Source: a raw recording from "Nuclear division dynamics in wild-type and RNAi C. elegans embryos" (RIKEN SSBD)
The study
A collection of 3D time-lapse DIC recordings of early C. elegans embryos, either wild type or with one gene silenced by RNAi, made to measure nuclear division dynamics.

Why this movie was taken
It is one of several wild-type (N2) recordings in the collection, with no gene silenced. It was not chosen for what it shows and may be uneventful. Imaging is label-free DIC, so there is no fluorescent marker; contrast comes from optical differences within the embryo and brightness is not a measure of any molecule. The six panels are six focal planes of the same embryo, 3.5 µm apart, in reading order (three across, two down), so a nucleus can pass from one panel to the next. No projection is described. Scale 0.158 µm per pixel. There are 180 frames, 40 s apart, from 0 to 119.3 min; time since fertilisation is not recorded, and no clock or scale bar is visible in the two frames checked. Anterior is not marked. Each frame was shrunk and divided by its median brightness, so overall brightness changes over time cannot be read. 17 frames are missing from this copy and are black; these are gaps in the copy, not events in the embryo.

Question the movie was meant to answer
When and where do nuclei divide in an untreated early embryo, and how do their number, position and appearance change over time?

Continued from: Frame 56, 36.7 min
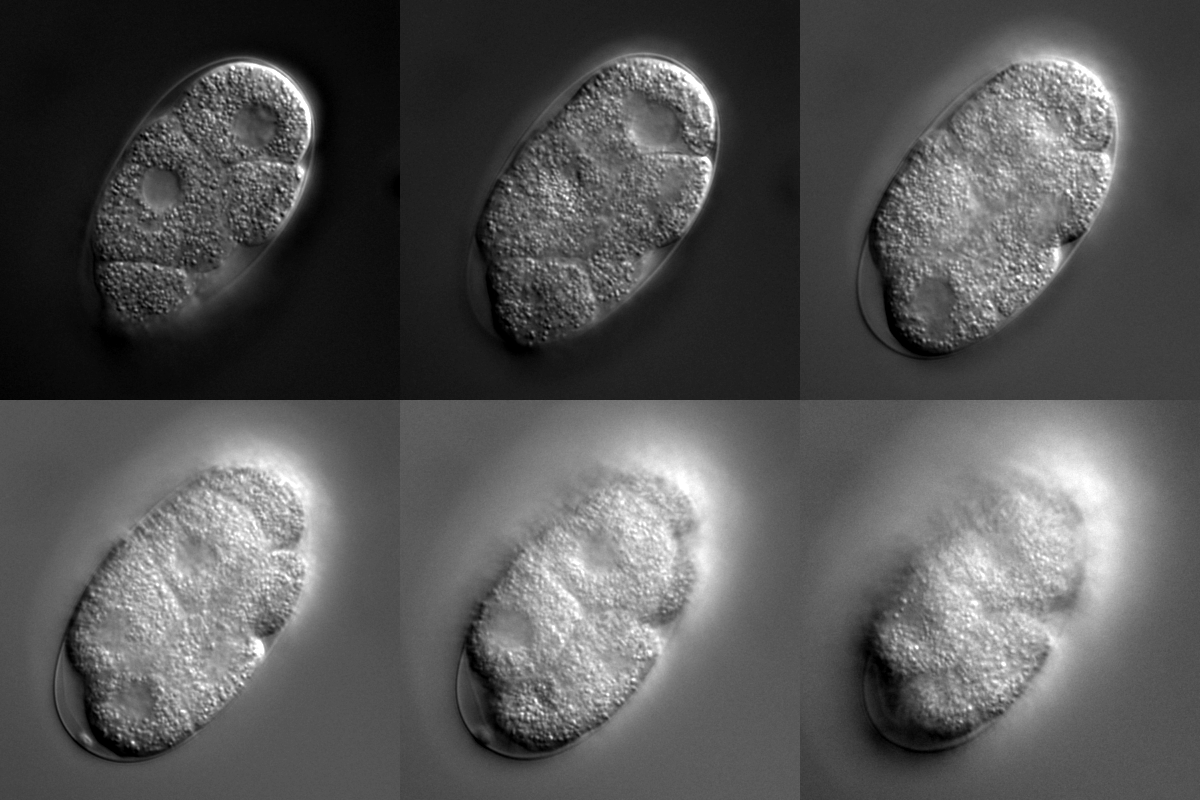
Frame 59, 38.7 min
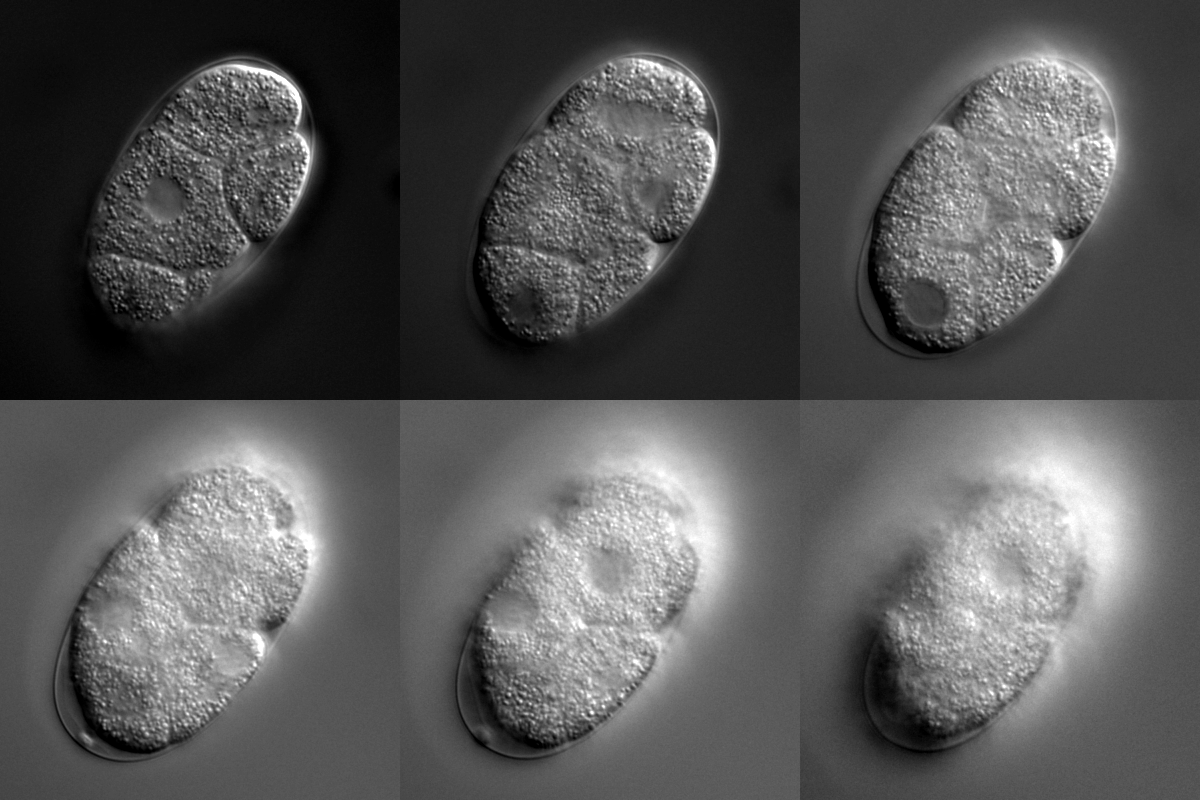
P2 has now entered mitosis, last of the four-cell-stage cells to do so, while EMS's daughters rebuild their nuclei. P2's large nucleus softens at 37.3 min, and by 38.7 min a long smooth region in the second plane replaces it, consistent with envelope breakdown and spindle formation. P2's boundary with its dorsal neighbours also notches more deeply at the shell, probably from mitotic rounding. The spindle appears to run obliquely from dorsal to ventral; in other work, P2 divides into C and a smaller germline cell, P3, beside E. No furrow divides P2 yet.

Small smooth nuclei are re-forming in E (second plane) and probably MS (fourth), so EMS has probably finished dividing. All four AB granddaughters appear to remain in interphase; ABpr's nucleus becomes larger and sharper in the fifth plane.

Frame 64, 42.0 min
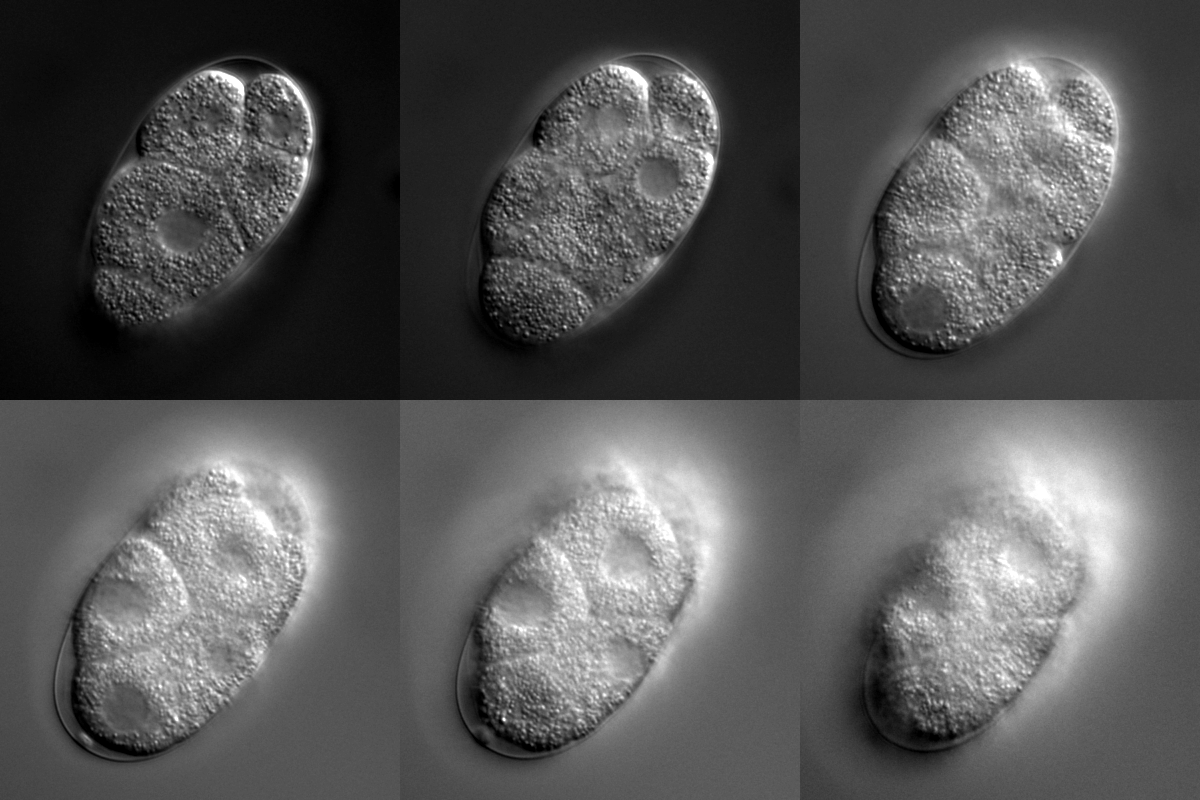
P2 completes its asymmetric division into a larger dorsal cell, probably C, and a smaller ventral one, probably P3, making an eight-cell embryo. A posterior notch at 39.3 min deepens by 40.0 min; the new boundary spans the shallow plane by 40.7 min. By 42.0 min each daughter has a small re-forming nucleus. P3 lies beside E, as the dorsal-ventral spindle predicted; in other work, P2's polarity reverses before this division, keeping the germline cell against the gut founder.

E's nucleus sharpens into a round disc in the second plane, consistent with continued import and decondensation. MS's shifts toward the fifth.

ABpl and its nucleus shift ventrally, while E's bulging boundary with it straightens, probably through repacking and active cortical movement. In deeper planes, ABar probably rounds into a smooth dome. This may reflect rising cortical tension before mitosis, but nuclei remain visible in all four AB granddaughters, with no spindle or furrow.

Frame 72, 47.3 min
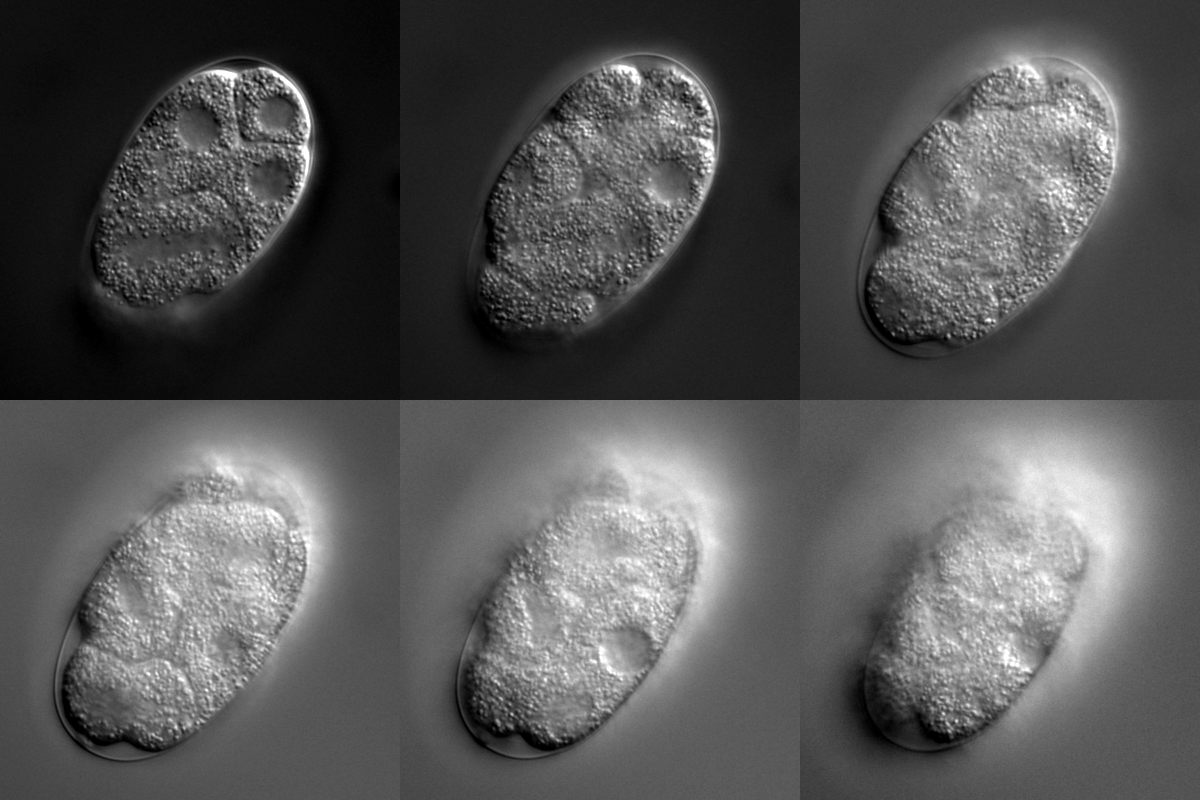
All four AB granddaughters have entered mitosis nearly together, while E, MS, C and P3 remain in interphase, so the AB lineage again leads. ABpl rounds up by 44.0-44.7 min, its nuclear edge softens at 45.3, and by 46.7 a long granule-free spindle region crosses the cell. Rising cortical tension probably drives the rounding. The nuclei of ABal, ABar and ABpr also blur or disperse by 46.7-47.3 min, consistent with envelope breakdown.

ABpl's spindle lies oblique to the embryo's long axis. ABar's smooth region and domed outline now extend into shallower planes, suggesting a spindle tilted through the depth. In other work, Wnt from C orients ABar differently from its three cousins; the tilt fits, but the signal is not visible. A shallow anterior-ventral notch faces the middle of ABpl's spindle, so it may be ABpl's furrow starting, although rounding alone could produce it; no completed division is clear.

C and P3 have swollen, sharp nuclei, consistent with continued import. E's and MS's nuclei also remain distinct.

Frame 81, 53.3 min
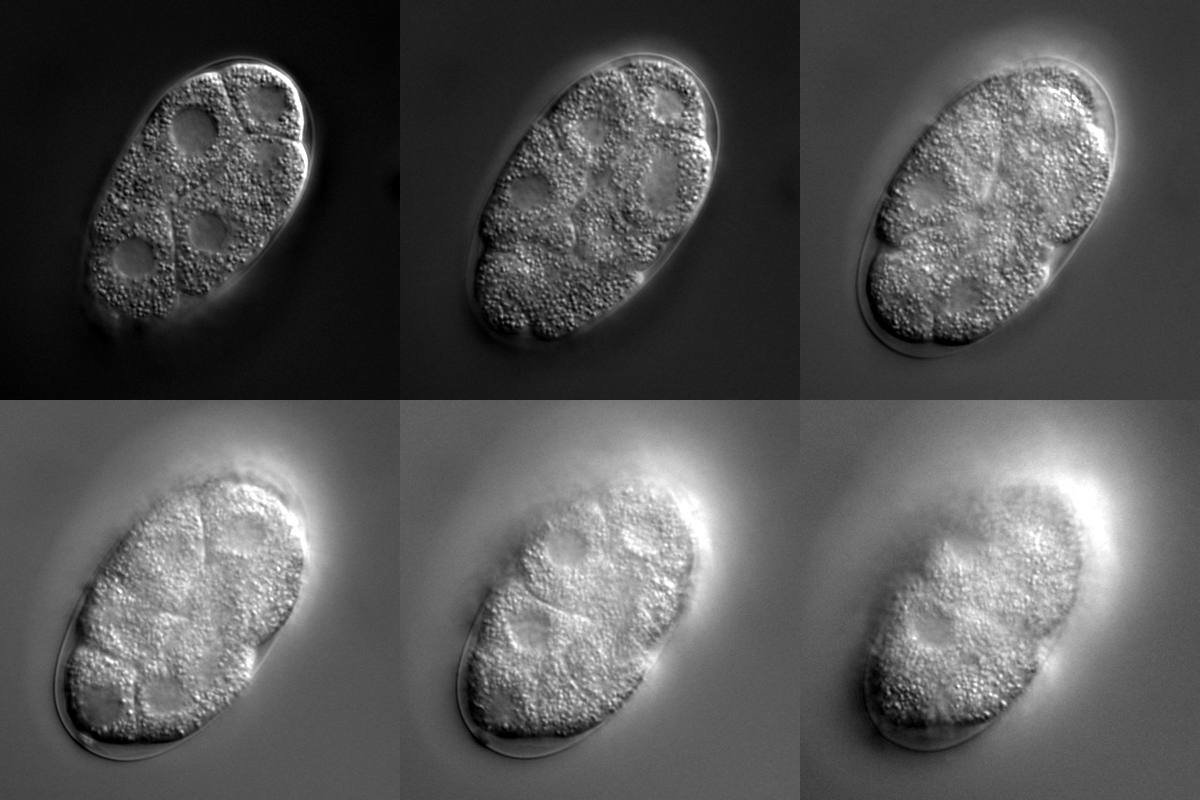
The AB lineage has completed its fourth round of division, giving eight AB cells and probably a 12-cell embryo, and MS, then E, is following it into mitosis. ABpl's shallow anterior-ventral notch deepens into a furrow by 48.7 min and separates its daughters by 49.3; their nuclei swell into large, sharp discs by 53.3 min. ABal furrows in the deeper planes at 48.0-49.3 min.

Two nuclei, probably ABar's daughters, lie one above the other in the second to third and fifth to sixth planes, as ABar's tilted spindle predicted. ABal's pair instead sits side by side anteriorly, and ABpr's probable pair lies in the deep posterior.

MS leads E. Its nucleus fades after 50.7 min and is a stretched clear region in the fourth and fifth planes by 52.7. At 53.3 min a notch cuts in from the ventral side across the middle of that region, so MS has probably begun cytokinesis. E's round nucleus has only now become stretched and soft-edged, which fits envelope breakdown, and E has no furrow. C's nucleus remains large and sharp. P3's shifts slightly deeper, so the P2 daughters lag again.

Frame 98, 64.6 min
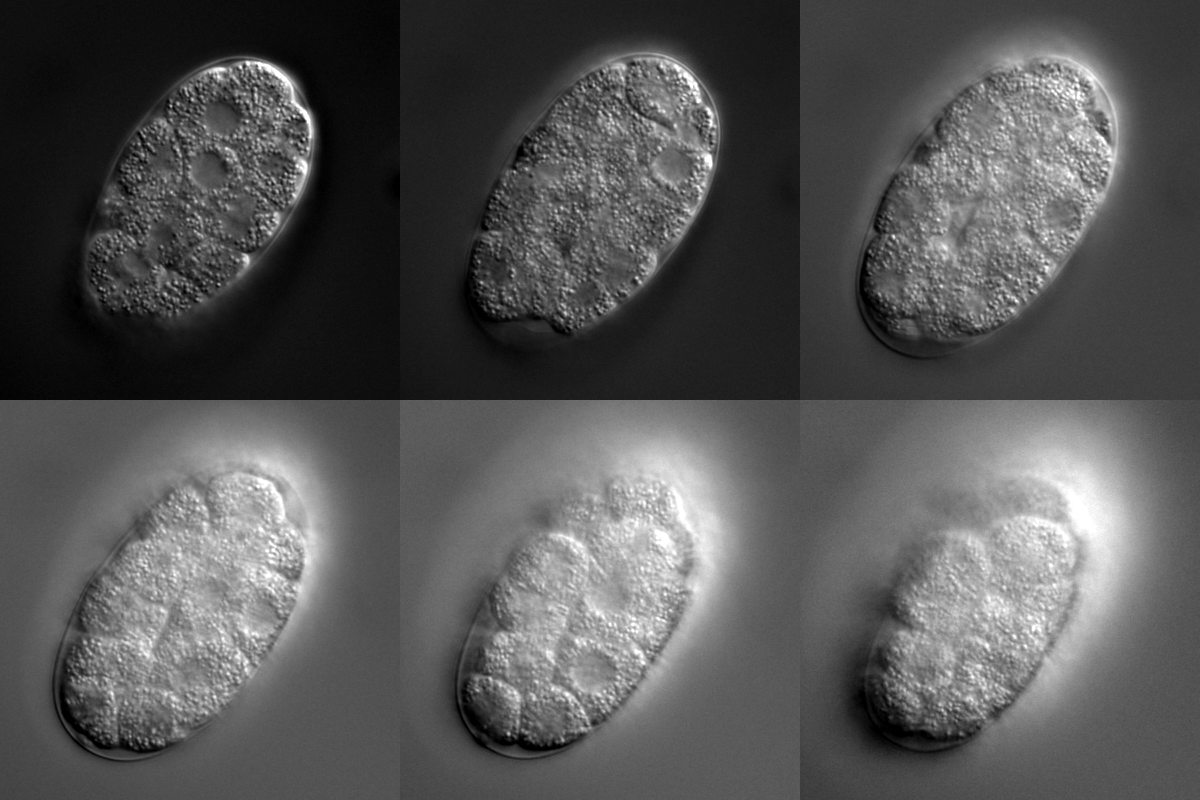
The founder cells divide in sequence and the fifth AB round starts. MS divides first: its ventral furrow deepens by 54.0 min, and MSa and MSp hold re-forming nuclei in the fourth and fifth planes by 55.3. E follows by about a minute. Its furrow cuts in at 54.7 min, separate from MS's, and Ea and Ep then hold sharp nuclei in the third and second planes.

C is next. Its spindle stretches through the first two planes by 57.3 min, a dorsal notch cuts in at about 58.7, and two round nuclei, probably Ca and Cp, remain in the first plane. P3 is last. Its nucleus softens and stretches from 62.0 to 63.3 min and is gone by 64.6, consistent with mitosis, although no furrow is clear yet.

Most AB nuclei stay distinct until about 60.6 min, then soften, stretch or vanish by 62.6-64.6, while anterior AB cells round into domes. ABpl's anterior daughter carries a long spindle at 63.3 min and two separate nuclei at 64.6, so the round has already reached division. The near-synchrony again fits shared AB cycle timing.

Ea and Ep remain near the ventral surface. In other work their apical myosin drives gastrulation around the 26-cell stage; no ingression is clear yet.

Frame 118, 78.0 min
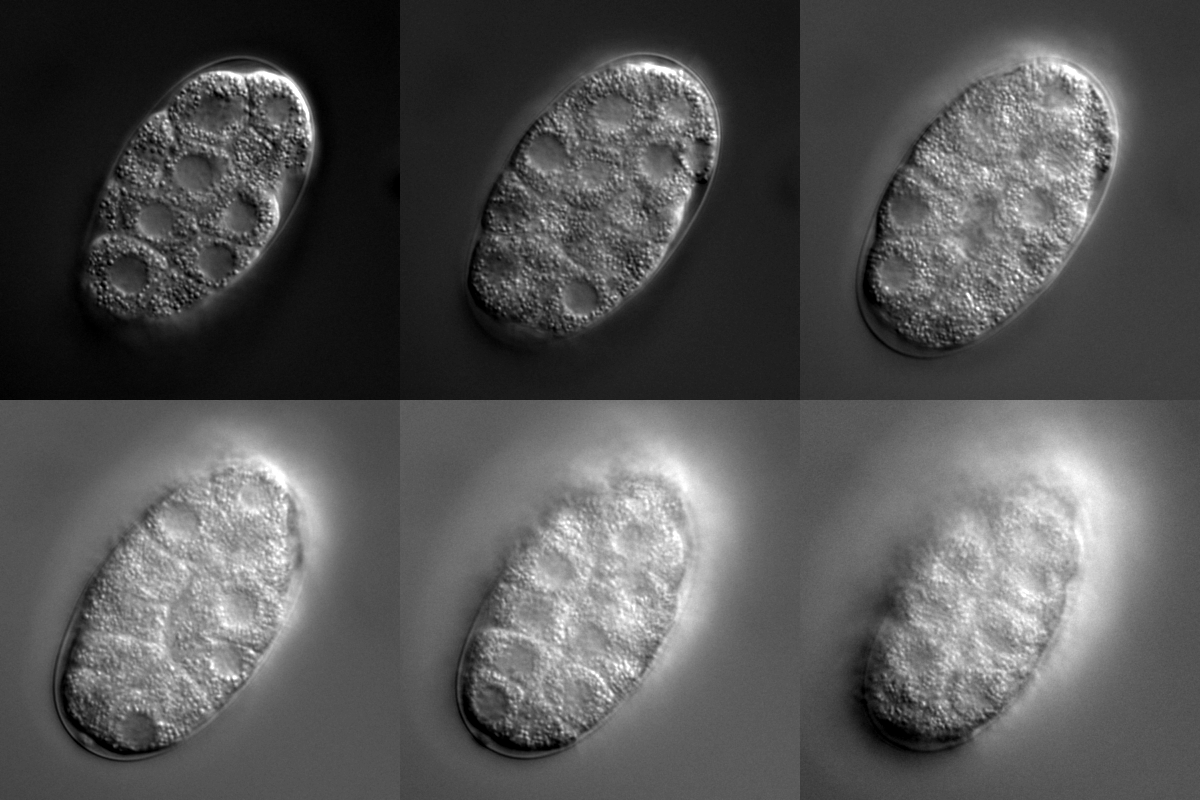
The embryo reaches about the 26-cell stage, where other work places the start of gastrulation (PMC3583717). P3 divides first, furrowing at the posterior tip by 65.3 min into a larger D and a small P4, which lies shallow and ventral against Ep. The AB lineage completes its fifth division: small smooth nuclei reappear across the planes from 66.6 to 69.3 min, then swell and sharpen, which fits import and decondensation, and 16 AB cells are probably present. MSa and MSp then divide. Their large deep nuclei soften at 71.3-72.0 min and are lost by 72.7, boundaries cut through at 74.0, and small nuclei return by about 75-76. MS's daughters have therefore cycled in about 20 min. Ca and Cp remain undivided; Cp's nucleus has sunk to the second plane, where it is still sharp.

Ea and Ep, the sisters of that shorter MS cycle, are still in interphase. Since 64.6 min Ep's nucleus has moved about 2 µm and Ea's about 3 µm away from the ventral shell, and a dark cleft deepens beside Ep. This could be early ingression, in other work driven by apical actomyosin while neighbours close over the gut precursors. Ordinary repacking remains possible, since neither cell is clearly covered.

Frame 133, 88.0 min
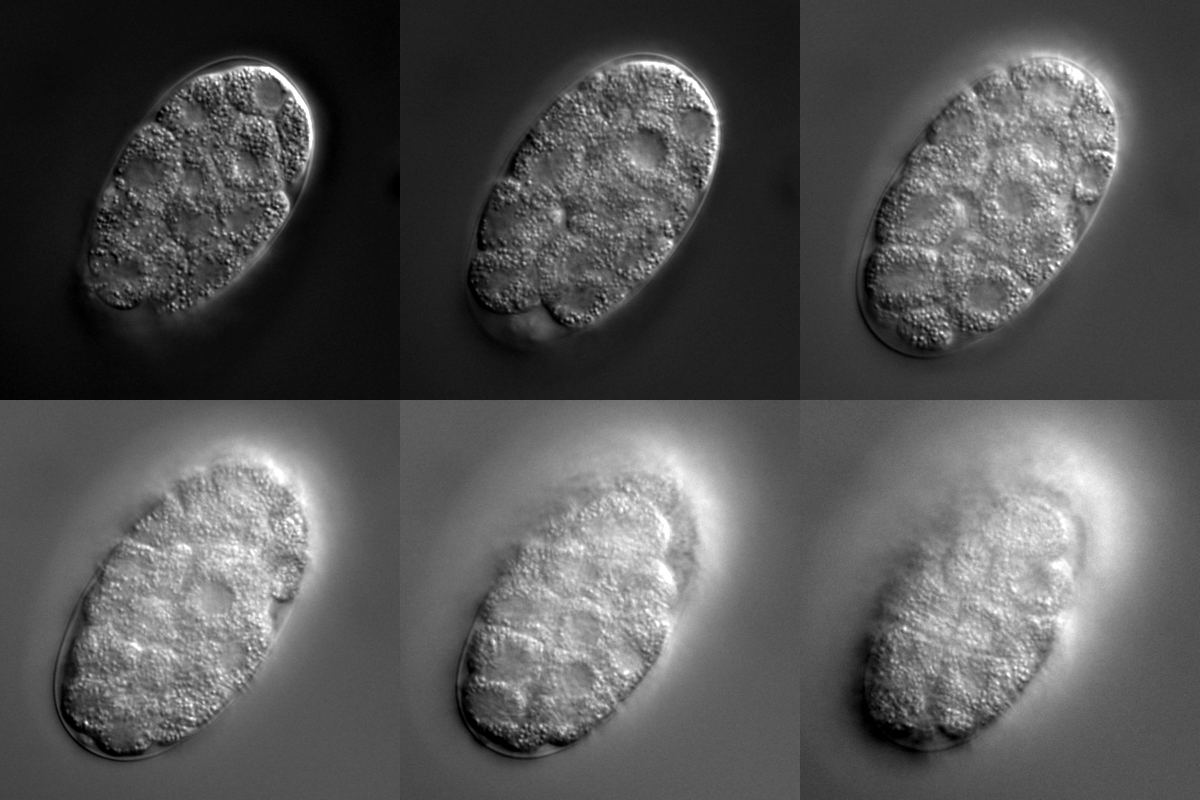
Gastrulation is now the best explanation for the gut precursors' movement, while the AB lineage enters its sixth mitosis. Ea's and Ep's nuclei stay sharp as they move a further 3-4 µm from the ventral surface, and from about 82 min a small, granular cell rounds up beside the ventral cleft. It is probably P4, since it sits where P3's division left the smaller daughter, and by 88.0 min it lies between the gut precursors and the shell. In other work, apical actomyosin draws E cells inward while MS, AB and D descendants extend over them and P4 blebs toward the cleft (PMC3583717). Full covering is not visible here.

Many AB nuclei soften between 84.6 and 86.6 min. By 88.0 min a stretched smooth region replaces one anterior nucleus, while anterior cells dome apart at the tip, consistent with mitotic rounding and early division. One nearby nucleus remains sharp, so synchrony is loosening. This round follows the fifth by about 23 min, against roughly 16 before, so the AB cycle is lengthening.

Ca and Cp divide just ahead of the AB cells. Their nuclei soften at 80.0 min, stretch by 80.7-81.3 and give way to smaller nuclei by 82.7-83.3 min, while a dorsal notch forms between Cp's daughters.

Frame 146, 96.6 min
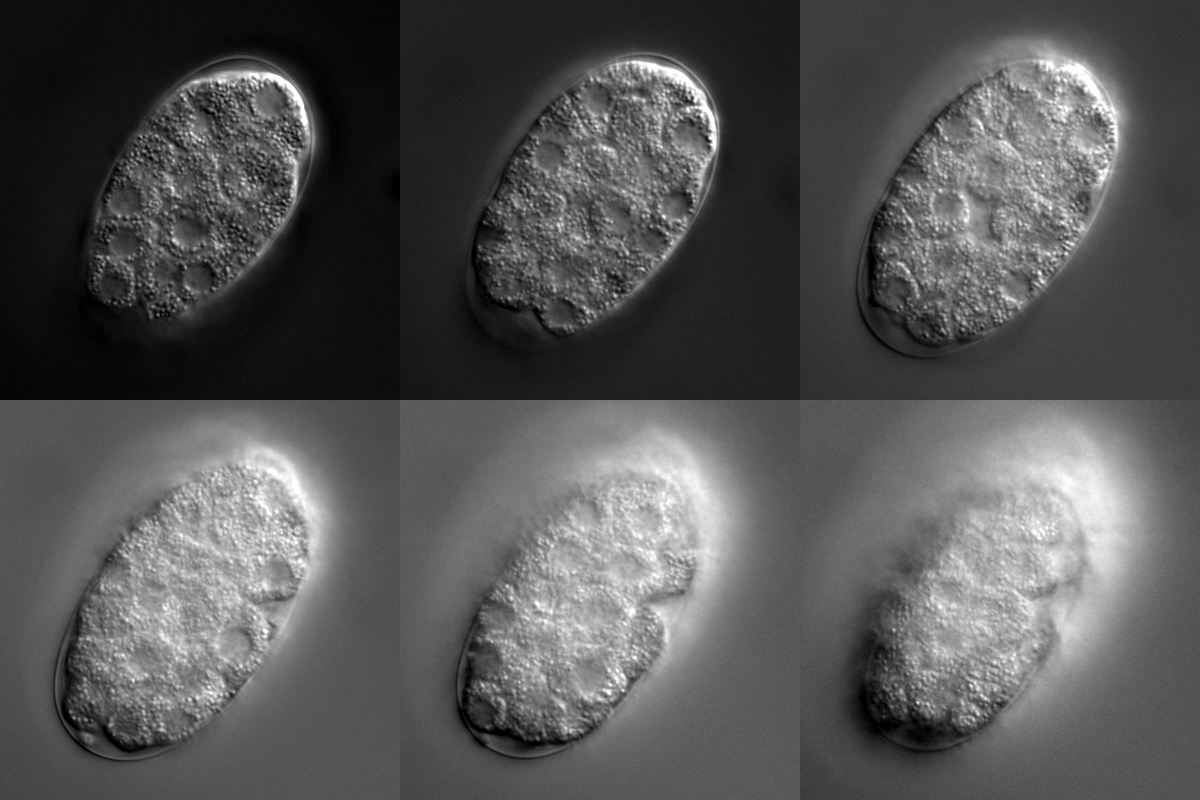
The gut precursors are now entering mitosis inside the embryo, after a much longer interphase than their neighbours. Ea's and Ep's nuclei stay large and sharp through about 93 min, by which time they lie roughly 6-7 µm further from the ventral side than at 64.6 min. Both stretch and soften at 94.0-95.3 min, and by 96.6 min neither large disc remains, consistent with envelope breakdown. This comes about 40 min after E divided, twice the interphase of MS's daughters. In other work, Ea and Ep take 40-42 min against 22-24 min for MSa and MSp, an extension that depends on WEE-1.1 (PMC4152275). Nucleated cells now lie between the gut cells' former positions and the ventral shell, and the shallow ventral outline is smoother, strengthening the case for ingression, although complete covering is not resolved.

The AB lineage has largely finished its sixth division, so about 32 AB cells are probably present. Small nuclei reappear from about 90.6 to 92.0 min, then enlarge and sharpen, while the anterior domes flatten into packed cells.

The ventral cleft beside the probable P4 persists in the fourth plane and cuts further inward in the fifth by 96.0-96.6 min. Several cells beside it still have sharp nuclei, so continuing gastrulation movement explains it better than mitotic rounding.

